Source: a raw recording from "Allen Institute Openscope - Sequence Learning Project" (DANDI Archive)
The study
Head-fixed mice on a running wheel passively watch three 2 s natural movie clips (A, B, C) while two-photon microscopy images visual cortical areas, before, during and after training on the fixed sequence A-B-C. It asks whether cortical neurons come to predict a learned sequence, and whether several areas do so.

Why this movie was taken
One of many recordings, not chosen for its content; a random-order session after five training sessions. Awake female mouse 703102 (149 days, Cux2-CreERT2;Camk2a-tTA;Ai93), primary visual cortex, 255 µm deep, 35 min into the session. GCaMP6f in upper-layer excitatory neurons brightens when a cell fires. Left: fluorescence. Right: same field as dF/F against each pixel's median in this clip, 0% black to +64% white; flickering speckle is noise. 1.21 µm per pixel; 142 frames, about 0.42 s apart (4 raw frames averaged), so brief events are blurred. Motion-corrected, smoothed, single plane. Onsets (s): B -1.2, grey 0.8, A 2.8, grey 4.8, A 6.8, 8.8, B 10.8, 12.8, A 14.8, 16.8, 18.8, B 20.8, grey 22.8, A 24.8, grey 26.8, C 28.8, B 30.8, A 32.8, 34.8, C 36.8, grey 38.8, C 40.8, B 42.8, grey 44.8, 46.8, C 48.8, A 50.8, 52.8, C 54.8, 56.8, B 58.8. Running: about 0 cm/s, except -1 at 30-33 s and 1-2 at 45-57 s.

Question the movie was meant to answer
Which cells change fluorescence, when, and is there any relation to clip, grey screen or running?

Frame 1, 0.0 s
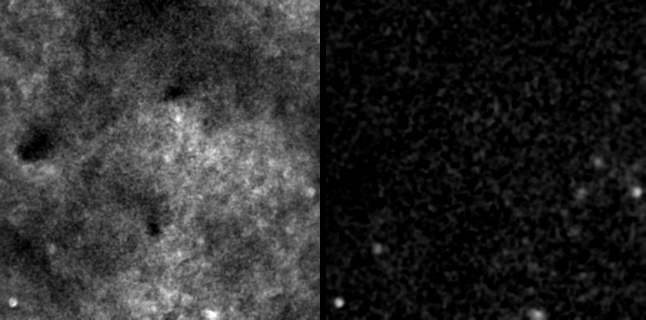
This is a sheet of upper-layer excitatory neurons in the primary visual cortex of an awake mouse, probably layer 2/3 at this depth. The cells are embedded in a felt of their own dendrites and axons, whose pooled GCaMP6f gives the diffuse glow; the dark gaps are most likely blood vessels, which contain no indicator and shadow the tissue beneath. When a neuron spikes, calcium enters through voltage-gated channels and binds GCaMP6f, which brightens quickly and dims over several hundred milliseconds, so the signal is a smoothed trace of firing. In other work, such neurons fire sparsely, each preferring particular image features, and running often raises their gain. The experiment asks whether training on A-B-C left these cells predicting the sequence, here tested with clips in random order.

Now the mouse is still and clip B is in its last second. Most neurons are near baseline, but a few soma-sized spots stand above their medians: the strongest are one at the field's edge, one in the opposite corner and one along the bottom border, with three fainter cells, two of them near the edge cell. This sparse set may be responding to B, but firing could have begun earlier or spontaneously; repeats of B at 10.8 and 20.8 s will test that.

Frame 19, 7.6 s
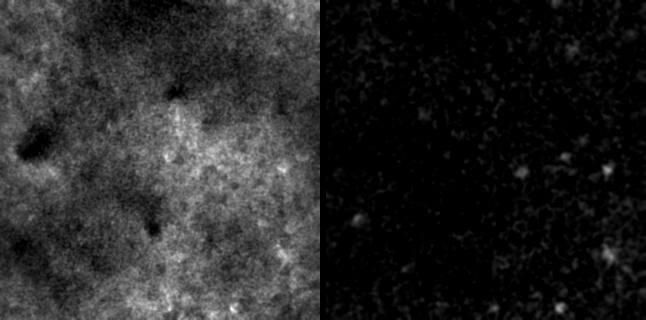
The population is firing in brief bursts of a few cells each, with membership changing from burst to burst. The edge cell lit during B has lost most of its signal by 0.8 s, just as the screen turns grey, so its spiking stopped before grey could act. The corner cell fades too, and it and the bottom-border cell are only faintly lit at 1.3 s. A central neuron then flares alone at 1.7 s, and late in grey, at 2.5 s, the corner cell flares more strongly than before with four cells that were quiet earlier. This weakens the idea that the corner cell is responding specifically to B. Anticipation of A seems unlikely because the order is random and the next grey is quiet at 6.3 s, so spontaneous activity is the likelier cause.

The corner cell fades through the first A and is still faint at 5.0 s. GCaMP6f usually decays faster than that, so it probably kept spiking. Otherwise that A finds the sheet nearly silent 1.0 s in, whereas the second A, 0.8 s in, lights about six different cells, modestly. They may prefer a particular moment in A, but one uneven pair cannot show it. The mouse stays still, so running explains none of this.

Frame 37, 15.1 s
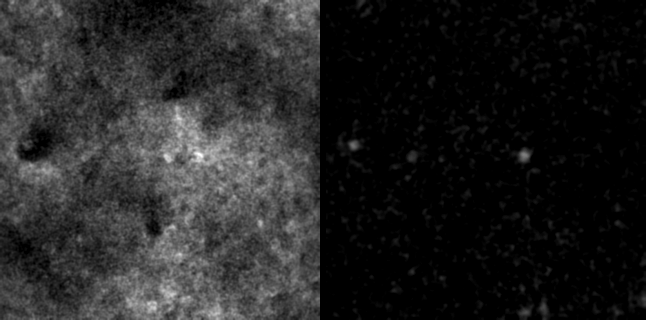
Firing stays sparse, but some neurons now return at the same moment of a repeated clip. One bottom-border cell peaks at 8.0 s, dims, flares again at 9.3 s and is nearly dark by 10.9 s, so it spiked in both back-to-back A clips. At 9.7 s, 0.9 s into the second of them, a cell between the large and lower vessels flares, and three neurons lit at this phase of the previous A glow again. The isolated A was near-silent here, so any tuning is not expressed on every trial.

B repeats more clearly. A low interior neuron and one toward the upper corner brighten 1.0 s into the first B, peak at 12.2-12.6 s and are almost dark by 13.5 s. Both rise again at 13.9 s, 1.1 s into the next B, beside a bottom-border cell that also fired late in the first. Falling and returning points to renewed spiking rather than slow clearance. The pooled neuropil glow also swells about 0.5 s into these two A clips and about 1 s into each B; in other work V1 neuropil answered gratings more reliably than nearby somata [PMC5519560]. The original edge and corner cells do not clearly return.

At 15.1 s, 0.3 s into A, three different cells are lit; one lies inside a vessel shadow, where a slight focal shift could mimic firing. The mouse remains still, so locomotion cannot explain the turnover.

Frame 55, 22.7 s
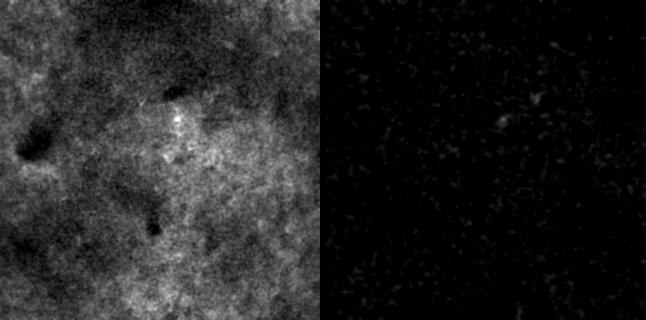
The sheet falls almost silent during much of three back-to-back A clips, but small repeatable responses to A and B show through. All three neurons lit at 15.1 s are dark by 16.4 s; even the one in the vessel shadow fades over about a second, as calcium clearing would, which favours spiking over a focal shift. Only faint flecks remain at 17.7 and 20.2 s. Between them, at 19.8 s and 1.0 s into the third A, the same three neurons that glowed 0.8-0.9 s into the 6.8 and 8.8 s A clips return weakly, with the cell between the large and lower vessels from 9.7 s. This supports tuning to a moment of A, although other A clips leave them dark. One small cell near the field's border brightens at 18.9 s, just 0.1 s into that A; its spikes more likely belong to the end of the previous clip.

B brings three scattered cells at 0.7 s. By 21.9 s, 1.1 s in, the low interior and upper-corner neurons that fired at this phase of the two previous B clips are both lit again, dimly, as the pooled glow swells. About half a dozen other cells join at 22.3 s, leaving a weak pair near the central neuropil at 22.7 s. Adaptation to repeated clips could explain the weak responses. The mouse stays still, so running cannot account for the lull.

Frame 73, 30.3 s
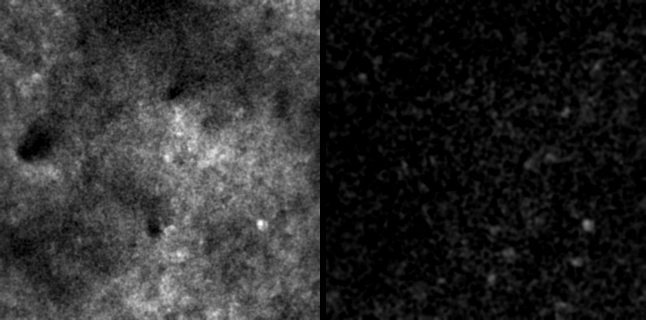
The cells fire in brief bursts with near-silence between them, in grey as well as in clips. At 23.1 s, 0.3 s into grey, two bright neurons and weaker companions flare and soon fade; given cortical and indicator lag, their spikes may belong to late B. The sheet is almost quiet at 24.0 s, then three scattered neurons are lit 0.4 s into A, including a bright one near the large vessel. That cell was also faintly lit at this phase of the 14.8 s A, a modest hint of an onset response, though the other two are different. All have nearly gone by 26.1 s, so their spiking was probably short.

In the next grey one upper cell rises 0.5 s in, and by 1.0 s four well-separated cells, not those lit in A, are bright without motion on the screen. One of them, and a central cell that joins at 28.2 s, also fired together in the grey at 2.5 s. The previous grey was nearly silent at a similar phase, so a general response to clip offset is unlikely; shared spontaneous input is my guess. The burst is mostly gone 0.2 s into C.

At 0.6 s into C the first of those grey-active cells rebrightens beside a new central neuron, so it is not tied to grey. At 1.5 s one further neuron stands out beside weak spots. The wheel record gives slight backward movement here without widespread brightening; the faint streak near the center could be neuropil activity or a small focal shift.

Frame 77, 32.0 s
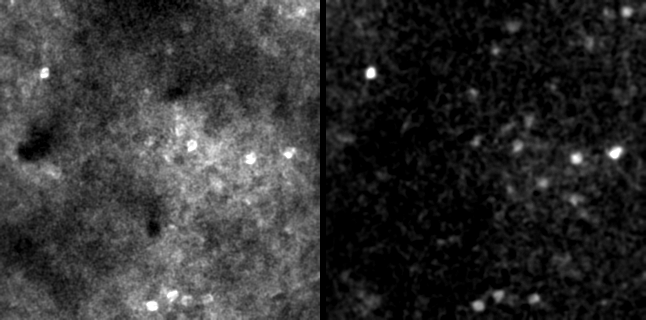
The sheet switches from near silence to its broadest burst so far, recruiting neurons in stages after B replaces C at 30.8 s. The cells lit late in C have faded by 30.7 s. A first scattered group brightens 0.3 s into B, including a bright spot below the small vessel, and is mostly fading at 0.8 s. By 1.2 s about a dozen other neurons are lit, the brightest near the field's edges, with a cluster along the bottom border.

This succession fits cells tuned to different moments of the clip, and it comes near the phase at which earlier B clips raised the pooled glow. However, the two neurons that fired about 1 s into all three earlier B clips do not clearly return, and those clips drew far fewer cells, so B alone cannot explain the burst. The wheel averages slight backward movement over 30-33 s, which is too coarse to say whether movement or firing came first; raised arousal could be increasing gain. A small focal shift may add to the fainter spots; the brightest cells are probably firing.

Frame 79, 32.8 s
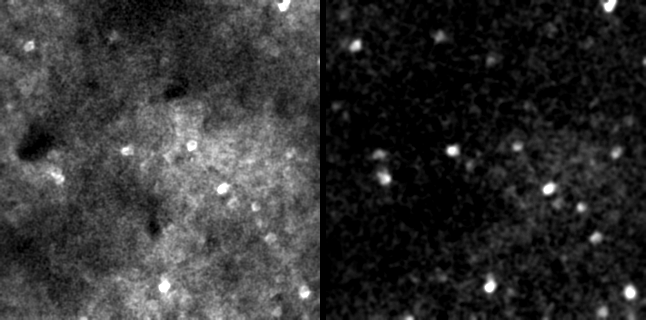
The broad burst continues to the end of B, but its membership turns over within 0.8 s. The bottom-border cluster and the bright cell near the field's side are mostly dark by 32.4 s, so their spiking was probably short. By then another cell near that side, one in the bright central neuropil and two low in the field have flared. The central cell then dims, while the two low cells stay bright, probably with continued spiking. At 32.8 s a top-border neuron, one beside the central neuropil and a cell next to the large vessel join strongly.

These cells cannot be answering the A due at 32.8 s, because cortical and indicator lag places their spikes in late B. A relay like this suits neurons driven by successive B images, but the 22.7 s B was only weakly active at this phase. Arousal accompanying the slight wheel movement may be raising gain. The vessel shadows change little, so a focal shift is unlikely to explain the brightest cells.

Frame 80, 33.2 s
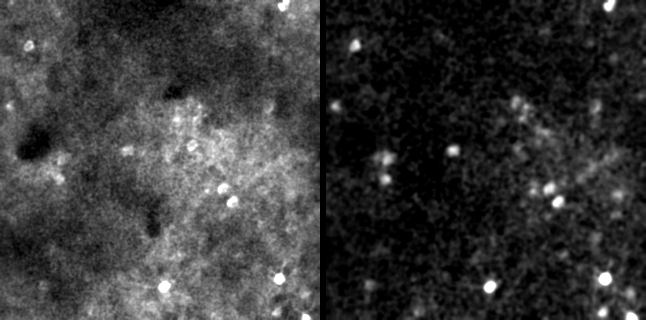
The population reaches its strongest activity of the movie so far as A replaces B, with some late-B cells fading while many new ones fire. The glow of the neuropil rises broadly with the somata, 0.4 s into A, about where earlier A clips tended to lift it, but much higher. An onset response added to raised gain would fit. The top-border neuron, the low interior cell and the upper-corner cell stay bright, probably from continued spiking plus slow calcium clearance, whereas several cells to the side of the central neuropil fall toward baseline and the bright central cell dims.

Two neurons now flare strongly: one beside that dimming cell and one low in the field, near a late-B cell that has mostly faded. Another brightens at the bottom corner. V1 latency and indicator rise would allow responses to A, but the central newcomer was already faintly lit at 32.8 s, so its spiking may have begun in late B.

A faint oblique streak beyond the central pair is probably a dendrite or axon lying in the plane, though a small focal shift could reveal one. The wheel's slight backward movement falls in the 3 s up to about now, so arousal may still contribute.

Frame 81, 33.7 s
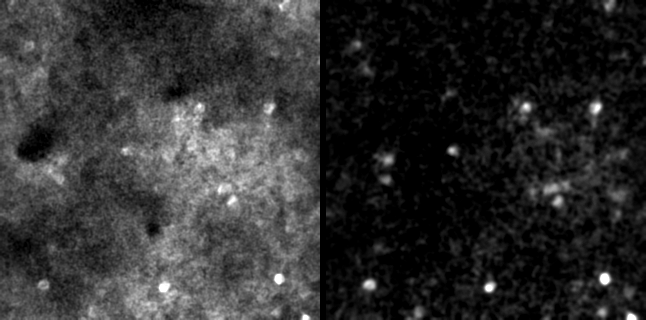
Activity drops by about half while a smaller set of neurons takes over, 0.9 s into A. The neuropil glow falls with it. The top-border and upper-corner cells have faded and the central pair has dimmed sharply within 0.4 s, about the pace of GCaMP6f clearance after a short burst, so their spiking has probably nearly stopped. The two brightest low cells and the bottom-corner cell outlast them, most likely because they are still firing.

Three other neurons brighten: one below the small vessel, one farther to its side and one low in the opposite half of the field. The two upper ones were already faintly lit, so their firing has probably grown. Their timing suits a later moment in A, but the first A was nearly silent at this phase.

The oblique streak fades together with the surrounding glow, which suits calcium clearing from a process, though a small focal shift remains possible. Wheel movement has stopped, and waning arousal might contribute to the decline.

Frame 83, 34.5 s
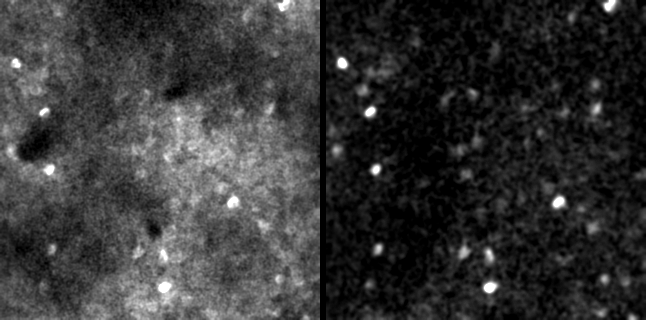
The population recruits a new set of neurons late in A, and both the number of lit cells and the neuropil glow climb again. At 34.1 s most earlier cells have dimmed, but one beside the large vessel flares and is still bright at 34.5 s. By then strong signals have also appeared in a cell near the field's edge, one on the other side of that vessel and one at the top border, with weaker ones near the lower vessel. One of the central pair, nearly dark at 34.1 s, is bright again, so it probably fired a second time.

One low cell stays bright throughout, likely from sustained spiking, whereas its low and bottom-corner companions fade. The next A has not started, and the wheel is still, so neither onset nor movement explains this. Particular late-A images may drive it, but earlier A clips were quiet at this phase, with a low pooled glow; shared spontaneous input or lingering arousal remains possible.

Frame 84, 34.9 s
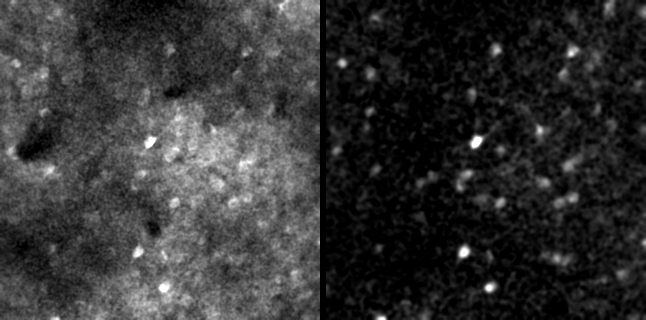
The population hands over again as one A gives way to the next, from a few strongly firing neurons to a wider, mostly weaker set. The cells at the field's edge, on both sides of the large vessel and at the top border have nearly gone dark within 0.4 s, as has the central-pair cell that refired, so they probably fired only briefly. The sustained low cell has dimmed but persists.

A neuron at the border of the bright neuropil flares from near baseline, with a thin process running obliquely from its soma, probably a dendrite sharing its calcium rise. The faintly lit cell near the lower vessel strengthens, a bottom-border cell brightens, and about ten others glow weakly, one beside the fading central cell.

Only 0.1 s into the new A, most of these spikes probably belong to late in the previous A, though averaging could catch the earliest onset response. The wheel is still; a slight focal shift could contribute to the faint cells.

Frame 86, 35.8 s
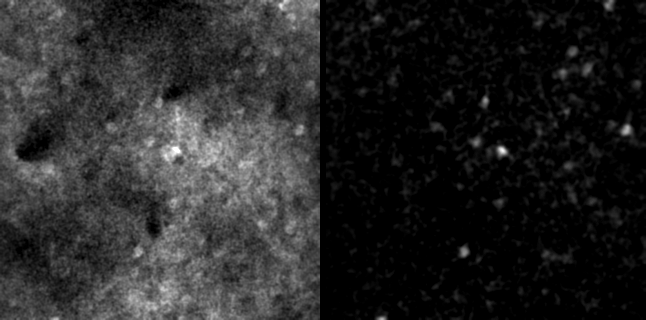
The population fires one more brief volley early in A, then falls nearly quiet by 1.0 s into the clip, ending the long run of bursts that began with B. At 35.3 s, 0.5 s into A, a group in the upper corner and several cells across the bright neuropil brighten, while the cell near the lower vessel strengthens; nearly all drop sharply by 35.8 s, so their spiking was probably short. This timing suits an onset response. The strongest cells differ from those that flared at this phase of the previous A, but one edge neuron among them also fired 0.4 s into the 24.8 s A, a limited hint of repeatable A timing.

A central neuropil neuron builds steadily from a faint glow to become the brightest cell, and one near the field's edge also grows, so both probably kept firing as others stopped. The neuropil-border cell and the sustained low cell decay gradually, suggesting slow calcium clearance with perhaps a few late spikes. The wheel is still; adaptation to repeated A or waning arousal could underlie the lull.

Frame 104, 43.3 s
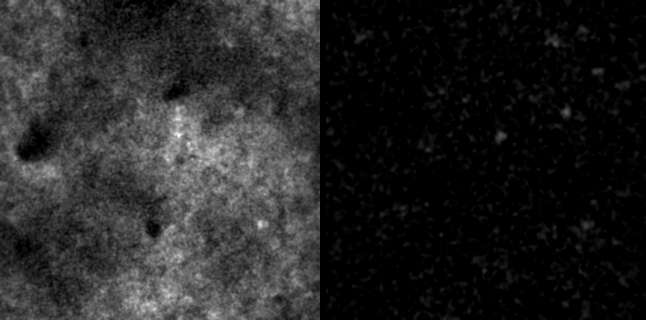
The sheet returns to smaller groups, more active than in the first half-minute, and C now gives a repeatable hint. A cell to the side of the lower vessel flares 1.1 s into C. At 38.3 s, 1.5 s into C, a cell above the bright neuropil and one beside the lower vessel flare, with a weaker one farther to its side. All three are nearly dark in grey at 39.5 s and at the next C's onset, then glow weakly at 42.1 s, 1.3 s into that C. The weaker, farther cell also fired 1.5 s into the 28.8 s C, so it has now answered this moment three times; the cell above the neuropil is less specific, having fired in grey at 27.8 s. They may prefer similar images, but this says nothing about prediction.

The central neuron lit early in A persists through C into grey and brightens again at 39.5 s, so it probably kept spiking; it is dark by 40.8 s. Its neighbour, which also fired in two earlier grey periods, joins it with a lower-corner pair. An upper-corner cell becomes the brightest of all at 40.0-40.8 s, spanning the change to C, so firing does not require a movie. Only faint spots remain 0.5 s into B. The mouse stays still, so running explains none of this.

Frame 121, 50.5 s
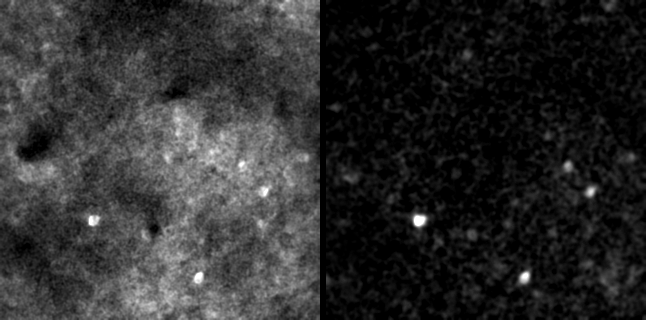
The population fires strongly across the end of B and the following grey, around the time slow running begins, then mostly quietens while running continues. The burst starts about 1.0 s into B, at 43.8 s, as the pooled glow swells as in earlier B clips, and peaks at 44.2 s; about ten cells are still lit at 44.6 s. The 3 s running averages rise only after 45 s, so most of this probably precedes the wheel. At 45.4-45.9 s, early in grey, a different set flares, including an oblique row beside the large vessel. The brightest spot in that row, also active 0.4 s into the 24.8 s A, fades as its neighbour peaks at 47.1 s, which suggests separate neurons rather than one dendrite. Both are gone by 49.2 s. Arousal is a plausible trigger for the second set, but spontaneous input could do the same.

In C, a cell to the side of the lower vessel grows from faint at 0.4 s to very bright at 1.7 s; it also flared 1.1 s into the 36.8 s C, a repeat that favours C images. The low cell and the larger of the side pair also fired in late B, so they are not C-specific. Of the earlier C trio, only the weaker member glows, at 0.8 s, which tempers that hint.

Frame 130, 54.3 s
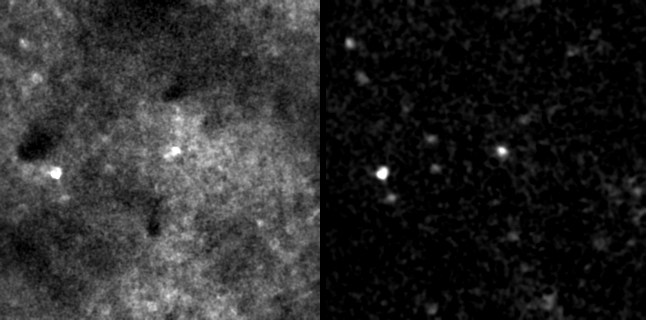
The population keeps passing activity between small groups as C gives way to back-to-back A clips, without a clearly repeatable set of A cells. The C-active cell beside the lower vessel peaks as C ends and fades by 51.7 s, 0.9 s into A, with its spiking probably over. Its neighbour toward the large vessel, bright by 51.3 s, dims at 52.2 s, rebrightens at 53.0 s, then fades by 54.3 s. This rebound points to renewed spiking, but only 0.2 s into the second A it probably began late in the first. A cell near the field's side does the same, becoming one of the brightest at 53.0-53.4 s.

The pooled neuropil glow swells to a peak 0.6 s into the second A, near its usual phase in this clip, so the wider network still follows A although most somata do not. At 1.4 s into the first A, a cluster toward the field's side and lower corner is lit. At nearly the same phase of the second, a neuron just below the large vessel is strongest, with a central neuron and two weaker upper-corner cells. The central one was also lit 0.5 s into the first A, so its timing differs too. Slow running continues without widespread sustained brightening, so any gain increase is not uniform; spontaneous input may drive much of the turnover.

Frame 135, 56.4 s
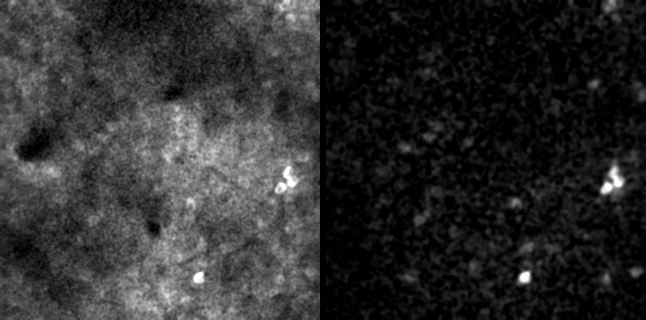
The population relays activity across the switch from A to C, then drops most of it before a tight cluster fires late in C. At 54.7 s, just before C begins, an upper-corner cell, one beside the small vessel, one beside the lower vessel and a bottom-border pair are already lit, so their first spikes belong to late A. The first three peak at 55.1 s, 0.3 s into C, so C's onset may have added spikes. The cell below the large vessel fades over about 2 s, too slowly for indicator clearance alone; it probably kept firing.

By 56.0 s most are dimming. Then, 1.6 s into C, three adjoining cells near the side and one low cell flare within about 0.4-0.8 s. The low cell fired at nearly the same phase of the previous C, 1.7 s in, so late-C images may drive it, though it also fired in late B. The trio does not match the side pair lit in that C: its members were dark then, and its lower member has fired in late B and across the two A clips. Shared local input is therefore as likely for the trio as a common image. Slow running continues throughout, so it does not set this timing.

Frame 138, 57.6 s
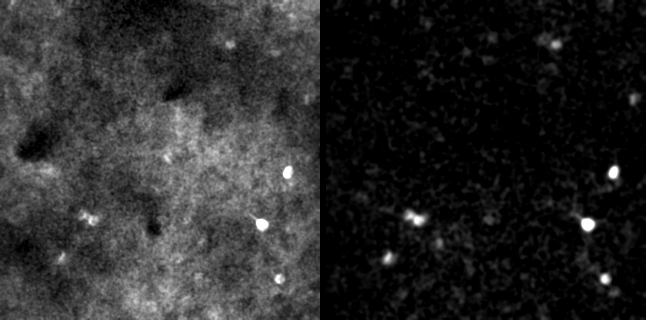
The late-C group breaks up, and a new, mostly separate set fires early in the next C. Two of the three adjoining side cells and the low cell dim by 56.8 s and are almost gone by 57.6 s, so their spiking was probably brief. The third holds its signal while the surrounding glow dips, then grows through 57.6 s, which suggests sustained spiking and shows that these neighbours do not simply share one drive.

A neuron below that trio jumps from near baseline to very bright by 57.2 s, 0.4 s into C, with a short process from its soma that is probably a dendrite sharing the calcium rise. It is the cell that fired about 1.3-1.5 s into three earlier C clips, so it favours C, but its moment has shifted and it also fired in an A. A cell near the lower corner grows more gradually. The cell to the far side of the lower vessel was already lit at 56.8 s, so its firing began in late C, as it did in the 48.8 s C; a neighbour joins by 57.6 s. These returns favour C-driven firing with loose timing. Running is ending without silencing the sheet.

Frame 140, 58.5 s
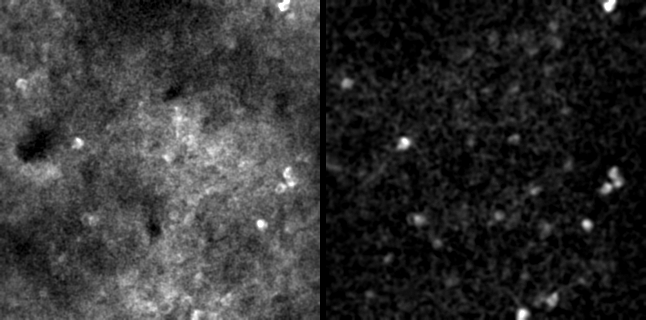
The population hands over to a broad late-C set that includes the same adjoining side trio lit near the end of the previous C. The two quiet members relight by 58.1 s, 1.3 s into C, and all three are visible at 58.5 s, although the member that stayed bright is now dimming. Return at nearly the same phase strengthens the idea that late-C images drive these neighbours, but they were dark late in the four C clips before that, and the lower member has also fired in late B and in A, so recurrent local input remains possible.

The strong neuron below the trio loses part of its signal and the lower-corner cell nearly vanishes, so their early-C spiking has probably slowed or stopped. The cells beside the lower vessel dim too. A neuron beside the large vessel and two at the bottom border flare within 0.4 s, while an upper-corner spot at 58.1 s gives way to a brighter neighbour, and the neuropil glow swells with them. Slight tissue movement may contribute to the faintest spots; with running ended, locomotion is not needed for this turnover.

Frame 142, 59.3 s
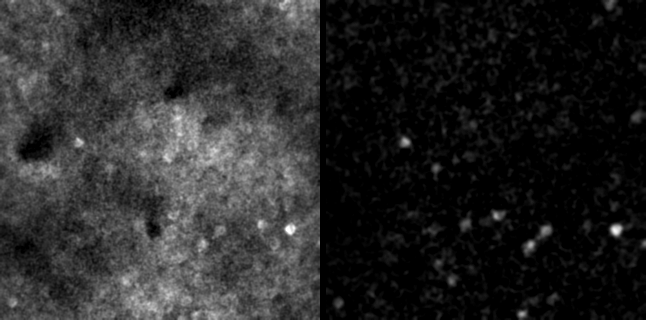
The population swaps its late-C set for a small, mostly different group as B begins, with the mouse now still. The side trio is already faint 0.1 s into B and gone by 0.5 s. That fall starts too early for B to have caused it, so their spiking stopped before C ended, which fits a late-C response. The upper-corner cell and the strong neuron below the trio fade as well, at about the pace of calcium clearance.

The cell beside the large vessel holds its signal to 58.9 s and then dims, while one bottom-border cell peaks as its companion declines. By 0.5 s into B, a neuron next to the fading one below the trio has flared from baseline, timing that suits an onset response. The pair low in the neuropil was rising by 58.9 s, so at least its upper cell began firing in late C. The same phase of the 42.8 s B held only faint spots, so this group shows no repeatable B tuning, and the clip is cut off before the phase, about 1 s in, at which earlier B cells returned.

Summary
These upper-layer excitatory neurons in primary visual cortex fire sparsely. Each burst of spikes lets in calcium that GCaMP6f reports as a glow fading over several hundred milliseconds, so a cell bright for longer is probably still spiking. A few scattered cells were active at a time, and membership kept changing. From 0 to 30 s small bursts came in clips and in grey, with a near-silent spell during back-to-back A clips (16-19 s). The broadest activity ran from about 31 to 35.3 s, through B and two A clips, peaking at 33.2 s, before most of it collapsed by 35.8 s. Firing then stayed more frequent than in the first half-minute, with another strong episode at 43.8-47.1 s. From 54 to 59 s small groups relayed activity through A, two C clips and B. Beneath the somata, the pooled neuropil glow rose and fell by a few percent.

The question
The movie shows that cells brighten and fade throughout, and that part of this is tied to the clip. A neuron's peaks fell at matching phases of a repeated clip more often than if clip labels were shuffled (91 matched pairs against about 50), even without the big burst or back-to-back clips. Two cells fired about 1 s into three B clips (11.8, 13.9, 21.9 s), three cells 0.8-1.0 s into three A clips (7.6, 9.7, 19.8 s), and one cell 1.3-1.5 s into three C clips (30.3, 38.3, 42.1 s). These are faint and miss many repeats, so single-cell tuning is still provisional. The pooled glow peaked about 0.4 s into A and 1.2 s into B, and did so in two other recordings of this mouse; no such fixed course was found for C. Grey does not silence cells, as bursts near 2.5 and 27.8 s show. Running has no simple relation: its 3 s averages cannot time onsets, the broad burst outlasted the slight backward movement, and activity was as high after slow running ended. Prediction cannot be judged from one random-order session.

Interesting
1. From 31 to 35.3 s, active sets succeeded one another across clip boundaries, and cells seen at fixed phases earlier mostly did not return. This could be image-driven firing under raised arousal, or an internally generated sequence. I am confident of the turnover, unsure of the cause. Test: compare cell order over many repeats and in grey, alongside pupil size.

2. The neuropil follows A and B more regularly than any one neuron. In other work V1 neuropil answered gratings more reliably than nearby somata [PMC5519560], and natural images were carried by sparse sets that vary between trials [PMC7018721]. Inputs may be steady while each cell's spiking is chancy. Confidence in the locking is fairly high; in its source, low. Test: image axons and somata separately over many repeats.

3. The side trio fired together late in two consecutive C clips but not in the four before, and one member stayed lit about 2 s while its neighbours fell and relit. Neighbours might share local input while keeping separate drives. Confidence in joint firing is fairly high; in shared tuning, low. Test: measure signal and noise correlations over many C repeats, then map inputs by targeted photostimulation.

